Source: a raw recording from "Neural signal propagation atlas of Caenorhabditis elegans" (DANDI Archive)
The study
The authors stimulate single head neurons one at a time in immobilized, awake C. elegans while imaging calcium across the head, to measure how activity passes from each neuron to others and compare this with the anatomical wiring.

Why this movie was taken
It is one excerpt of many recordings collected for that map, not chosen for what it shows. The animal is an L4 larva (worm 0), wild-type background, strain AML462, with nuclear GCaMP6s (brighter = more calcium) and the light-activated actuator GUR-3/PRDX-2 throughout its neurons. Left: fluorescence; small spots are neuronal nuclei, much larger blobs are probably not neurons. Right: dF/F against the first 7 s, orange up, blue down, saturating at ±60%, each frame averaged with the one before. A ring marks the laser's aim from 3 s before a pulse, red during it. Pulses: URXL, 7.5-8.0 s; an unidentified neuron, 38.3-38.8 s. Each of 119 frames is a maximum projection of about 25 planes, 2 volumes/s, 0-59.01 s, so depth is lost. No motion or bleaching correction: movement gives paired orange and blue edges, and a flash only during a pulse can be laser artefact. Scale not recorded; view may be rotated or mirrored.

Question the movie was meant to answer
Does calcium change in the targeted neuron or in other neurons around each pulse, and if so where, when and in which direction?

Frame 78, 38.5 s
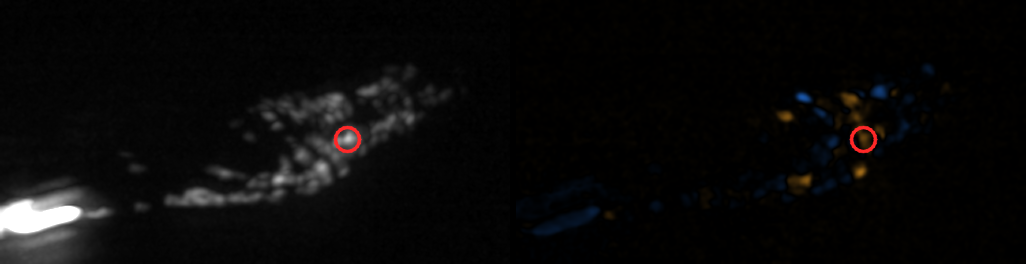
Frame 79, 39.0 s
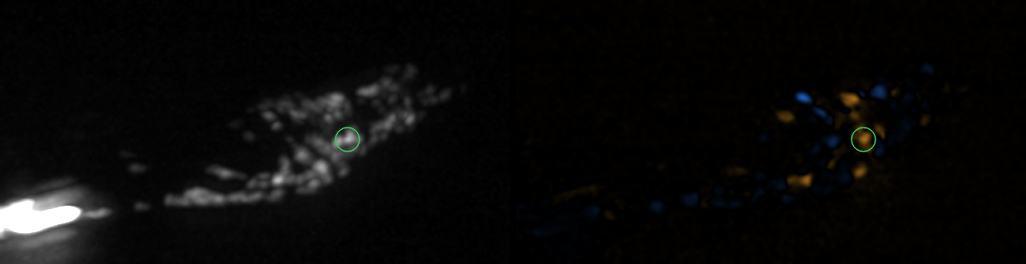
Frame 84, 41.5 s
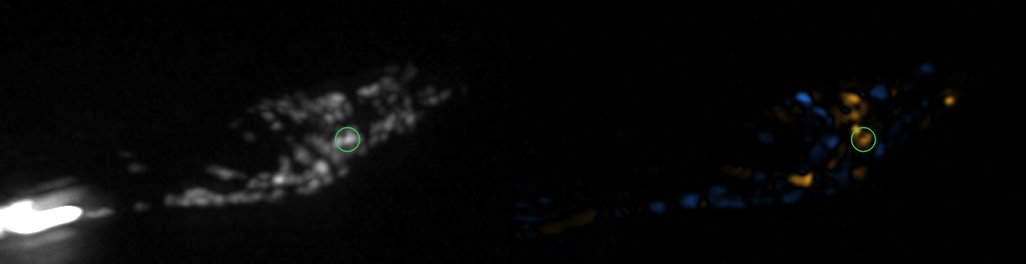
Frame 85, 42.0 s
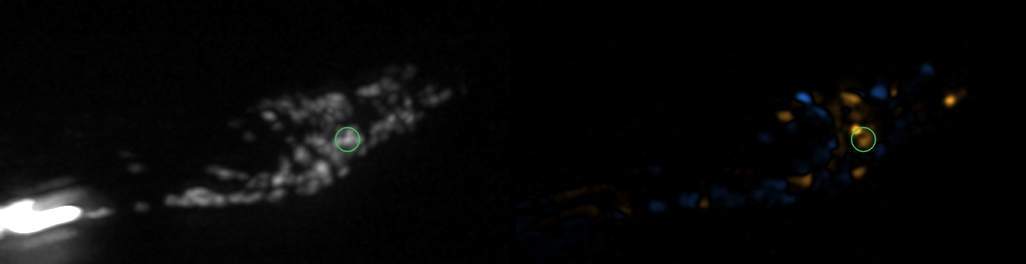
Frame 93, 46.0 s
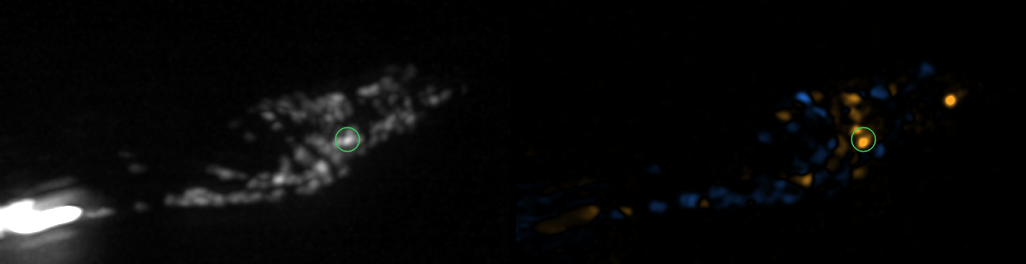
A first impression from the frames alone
The early small gain and the late twofold gain at the second target have different shapes and centres, so two cells may be responding. Seen: at 39.0-42.0 s the gain is broad, partly a crescent or diagonal band across the ring. From 43.5 s a compact nucleus-shaped focus appears lower in the ring, away from URXL, and dominates to the end, with the broader gain still around it. The notes read this as one cell taking a small step and then climbing. Inference: one directly driven cell may give the early broad gain, and an overlapping cell may give the delayed strong rise. That would turn the apparent slow actuator response into a possible transmission event hidden by the projection.

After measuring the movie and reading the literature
Two overlapping responses in one laser target
After one laser pulse, a weak broad brightening appears at once and holds while a compact nucleus slightly off-centre brightens over about four seconds; more than one source is likely, but this flattened movie cannot show whether the slow one was hit by the laser or driven by a neighbour.

What cannot be tested comes first: the projection has no depth, so which nucleus the laser struck is unknown.

In one pulse of one animal, the brightening at the second target has two parts. With the display curve undone and the field registered (shifts under 0.24 px), the gain at 39.0-40.5 s is a broken ring centred near the aim. The later gain is a compact, nucleus-like focus about 2.5-3 px below it. The centroid moves 2.0 +/- 0.35 px, against at most 0.7 px vertically in two single-looking responding cells. The parts keep different time: the upper and left flanks step up 18-23% and then barely change, while the focus reaches about twice its starting brightness. A single hidden nucleus of fixed shape would brighten in one ratio everywhere; the focus rises about 1.5-fold between early and late and the flanks about 1.0-fold. More than one contribution is therefore likely. A third neuron on the ring's rim also flares and decays.

The reader's transmission reading is weaker but alive. The focus is not silent until 43.5 s: 14-18% of its final amplitude is present in the first clean volumes, though some may leak from the broad gain. Its steepest climb, from about 41.5 to 45 s, comes with rises in two other cells, which I count against my own reading. Slow direct responses do occur here, but not always: of four other named targets with usable timing, URXL and I1L took about 5 s to half-height, while ADLL and AVEL took under 1.5 s. Only I1L is visually isolated, and URXL shows the same split as this target.

I favour the compact nucleus being the target itself, responding slowly, with a weak contribution from overlapping cells (about 50%). A lasting laser effect on fluorescence could make the early step, although three other flashes left none. Maximum projection certainly mixes cells here and may shape the crescent; frame averaging does not create the split, because the single-frame left panel shows it.

The source paper, the nearest work I opened, picks targets and tracks nuclei in 3D and reports that most, not all, close neighbours stay unresponsive. I found no account of this event there. What is new is one ambiguous pulse, resolvable from the raw volumes.

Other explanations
1. Reader's version: early gain is the direct cell, late focus a driven neighbour. About 0.2. For: different centres and times; main climb starts about 3 s after the pulse together with other cells. Against: 14-18% of the focus's amplitude is prompt, and it lies near the aim; but that prompt part could be leakage from the broad gain.
2. One nucleus only, masked in the maximum projection. About 0.07. For: the hole sits near the brightest pre-pulse nucleus and S also steps early. Against: ratio test above; one additive source with halo fits worse than compact plus held broad term (chi2 2885 vs 1622). A cell that changes shape or blurs through depth is not covered.
3. Early step is a lasting laser effect on fluorescence (photoconversion, or bleaching making the hole), late focus still the target. About 0.18. For: instant, aim-centred, holds; post-pulse dips at the aim in other5/other6. Against: 3 flashes (the unidentified target in other5, the first in other6, I1L) left no matching residual gain, though I1L's flash was weak.
4. Movement or refocusing. Under 0.05. Registered shifts under 0.24 px, no persistent paired blue edge; depth shifts untested.

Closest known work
Nearest opened: PMC10632145, same data; it covers autoresponses and neighbour responses in general. Left as new: only this one unidentified-target pulse, split into two parts in projection. PMC11228852 (TWISP, passages opened): same actuator, mechanism uncertain, rise and fall times like odour responses; no such split found. PMC9521893 (passages opened): light responses fast in I2, slow in PHA and ASH; natural receptors, other stimulus. PMC13014349 (abstract only): off-target two-photon stimulation of proximal neurons, other system. PMC10515957 (abstract only): projection imaging mixes cells and needs demixing. PMC4575167 (abstract only): GCaMP green-to-red photoconversion in blue-green light, not a lasting green gain at 850 nm.

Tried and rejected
Motion: measured, rejected in-plane. Saturation: none in the target after the pulse; the ceiling flag in a check covered the drawn ring. Sweep alternation: frame pairs. Explicit max-projection models fitted badly for one AND two cells and were replaced by the ratio test. In a check the broad term fitted as a sheet, not a nucleus, so it does not show a second nucleus. Not used in the slow/fast count: RIAL (no onset), the other2 target (onset later than half-time), the other5 unidentified target (late peak about 10 px off aim, spread out), both other6 targets (no clear response). Early maps in other3, other4 and other6 are affected by motion, alternation or dips.

